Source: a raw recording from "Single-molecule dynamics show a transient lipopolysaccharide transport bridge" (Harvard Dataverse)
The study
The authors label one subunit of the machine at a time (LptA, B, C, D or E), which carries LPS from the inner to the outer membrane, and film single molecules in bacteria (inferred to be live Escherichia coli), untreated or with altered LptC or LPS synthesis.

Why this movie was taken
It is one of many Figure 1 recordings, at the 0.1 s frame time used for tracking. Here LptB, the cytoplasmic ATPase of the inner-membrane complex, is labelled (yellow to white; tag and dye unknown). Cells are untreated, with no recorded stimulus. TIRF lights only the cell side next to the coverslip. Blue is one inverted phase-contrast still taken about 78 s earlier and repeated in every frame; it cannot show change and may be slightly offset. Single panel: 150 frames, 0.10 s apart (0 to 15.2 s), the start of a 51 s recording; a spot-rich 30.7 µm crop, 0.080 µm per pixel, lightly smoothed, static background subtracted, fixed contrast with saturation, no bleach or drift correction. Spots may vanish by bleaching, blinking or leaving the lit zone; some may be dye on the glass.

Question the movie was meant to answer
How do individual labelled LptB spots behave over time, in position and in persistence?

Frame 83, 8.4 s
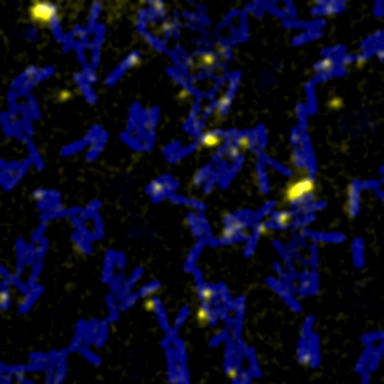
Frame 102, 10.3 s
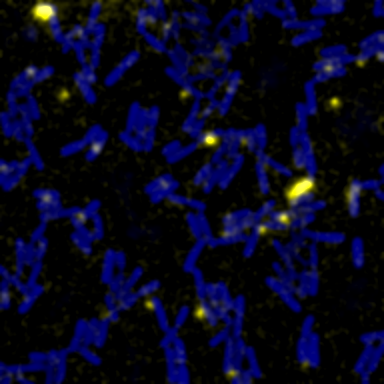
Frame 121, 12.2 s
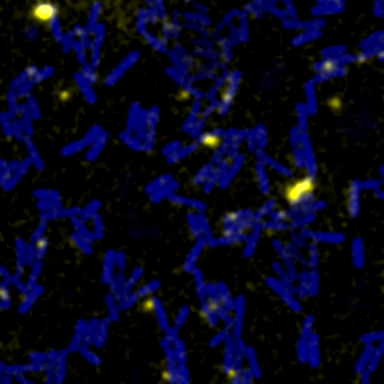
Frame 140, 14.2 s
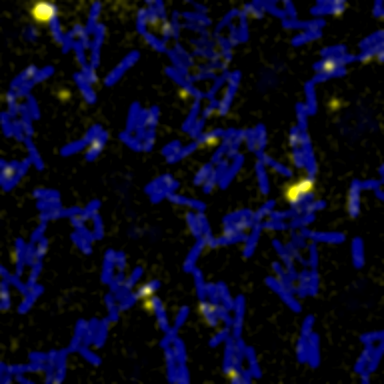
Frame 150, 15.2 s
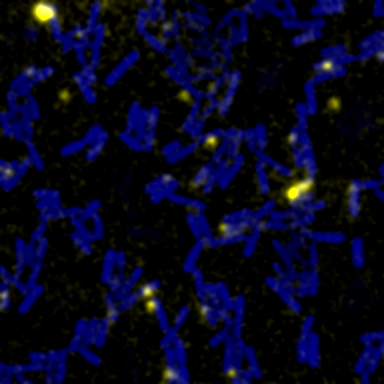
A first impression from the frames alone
LptB signal spreads along most of one cell within about 0.3 s. Seen: the signal is compact on this cell at 12.1 to 12.2 s, forms a bar along most of its length (roughly 1.5 to 2 µm by eye) at 12.5 s, and is haze by 12.9 s. Inference: one molecule spreading that far in 0.1 to 0.3 s would need a diffusion coefficient of a few µm²/s. That is far above the guessed 0.05 µm²/s for LptB2FGC and fast for any inner-membrane complex. LptB may therefore have detached from LptFG into the cytoplasm. Alternatively, several labels lit together or the cell moved closer to the lit zone. The notes read this as membrane diffusion, which this speed argues against if only one molecule is involved.

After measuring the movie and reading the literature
Brief glowing bar is not one spreading molecule
In one bacterium, labelled LptB lit up as a bar along the cell for about a fifth of a second, but the spot seen just before had nearly vanished first and the bar held more than one label's light, so it does not show one molecule coming loose and spreading; what caused the bar is untested.

Tests that could not be run come first. Release of LptB from its membrane partners LptFG needs millisecond frames, an LptF or LptG control and a binding-dead LptB; none is here. Movement of this one cell cannot be tested, because the cell image is a single still. The runnable test, conservation of light, went against the reader's reading.

LptB is the ATPase on the cytoplasmic face of the LPS exporter. In 1 cell, at 1 moment, its signal forms a bar about 2.2 µm long (frame 124, 8.9 SD). By frame 125 it is two lobes, by 127 baseline.

The spreading is not seen. The still series skipped frames 122-124. The focus of frames 120-121 has nearly vanished at 122 (2.7k excess) and the bar follows at 22.5k. Relative to the frame-121 peak (16.7k) the rise is only 1.35-fold. One focus lost early in this cell costs about 9.6k, so the bar is over two such units. That unit is uncertain: some foci here hold 16-25k.

The apparent spreading is thus a product of excerpting: stills joined two separate appearances. The bar itself is in consecutive frames and is not a splice, though 100 ms averaging, smoothing and the zero floor can merge neighbouring spots into a smooth bar and hide faint haze.

The speed argument also fails. One molecule at 2 µm²/s blurs to about 0.7 µm in simulation, and even at 7 gives such a bar about 1% of the time. In the nearest paper I opened, SecA's fast population is 2.09 and cytosolic eYFP 7.08 µm²/s.

Several labels in view together is likeliest, about even odds. This cell shows about six sudden rises of one focus or more in 150 frames. Dim, even, brief bars number 3 of 65 long bars in six movies: this one, one in LptB-006 and one in membrane-anchored LptC. A bar alone is therefore no sign of release into the cytoplasm, though the other two are fainter.

Measurements against my reading: slow molecules rarely tile a cell so evenly (0 for two, 0.5-1.3% for three); spot fits do not fix the number; arrival and loss are nearly joint; and a neighbouring focus shifts about 2 px at the same time. A fast multi-dye object or a small cell movement remains possible, although near and far cells did not brighten and a stuck spot stayed put.

The source paper could not be opened, and no search returned live-cell LptB release. Nothing new is established; as evidence for detachment, this event counts for little.

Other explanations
1) One fast object with two or more dyes (doubly labelled LptB dimer, tagged fragment, aggregate, loose dye): about 30%. For: evenness, joint arrival and loss, gap at frame 122, foci of 16-25k in this cell. Against: very high D needed; a single object gives such a bar 1.1% of the time at D=7, 1.5% at 12, 10.5% at 30 µm²/s.
2) This one cell moved or tilted toward the glass: about 12%. For: whole-length brightening; a neighbouring focus shifts about 2 px at the same moment. Against: no brightening in near or far cells, stuck spot still. Cannot be tested for this cell alone, since the phase image is one still.
3) One singly labelled LptB detached and spreading from the focus: about 4%. Against: light not conserved, gap at frame 122, more than one unit of light; at 2 µm²/s median simulated width is only 0.72 µm with none of 1,500 qualifying.
4) Splice, drift or display artefact making the bar: under 4%.

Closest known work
Nearest opened: PMC7809386 (opened), single-molecule tracking of the ATPase SecA in E. coli. Same: a membrane-partnered ATPase with slow and fast populations (fast 2.09 µm²/s, 27%); it lists cytosolic eYFP at 7.08 µm²/s. Differs: SecA, many tracks, 10 ms frames. Left as new here: nothing established; only one unexplained LptB bar.
PMC8727689 (opened): Lpt complex stability by blot; no LptB tracking in the passages read. 
PMC4276291 (opened): membrane protein and lipid mobility in E. coli by FRAP and TIRF. 
PMC10050076 (not opened; abstract): diffusion from motion blur in single-molecule images. 
PMC12075633 (not opened; abstract): single-molecule subunit dissociation in an ECF ABC transporter; different subunit and system. 
PMC5082905 (not opened; abstract): LptB residues coupling ATPase and extraction.

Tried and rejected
The first elongated-event detector missed the target; the second found it but its flatness filter rejected it; neither count is used. The rule of a check recovers it. My earlier by-eye statement that no second smooth, dim event exists was wrong under the numeric test (3 of 65) and is withdrawn. Simulations assume free 1D motion in a 3.4 µm rod, no noise, no lit-zone depth; they are order-of-magnitude support only.

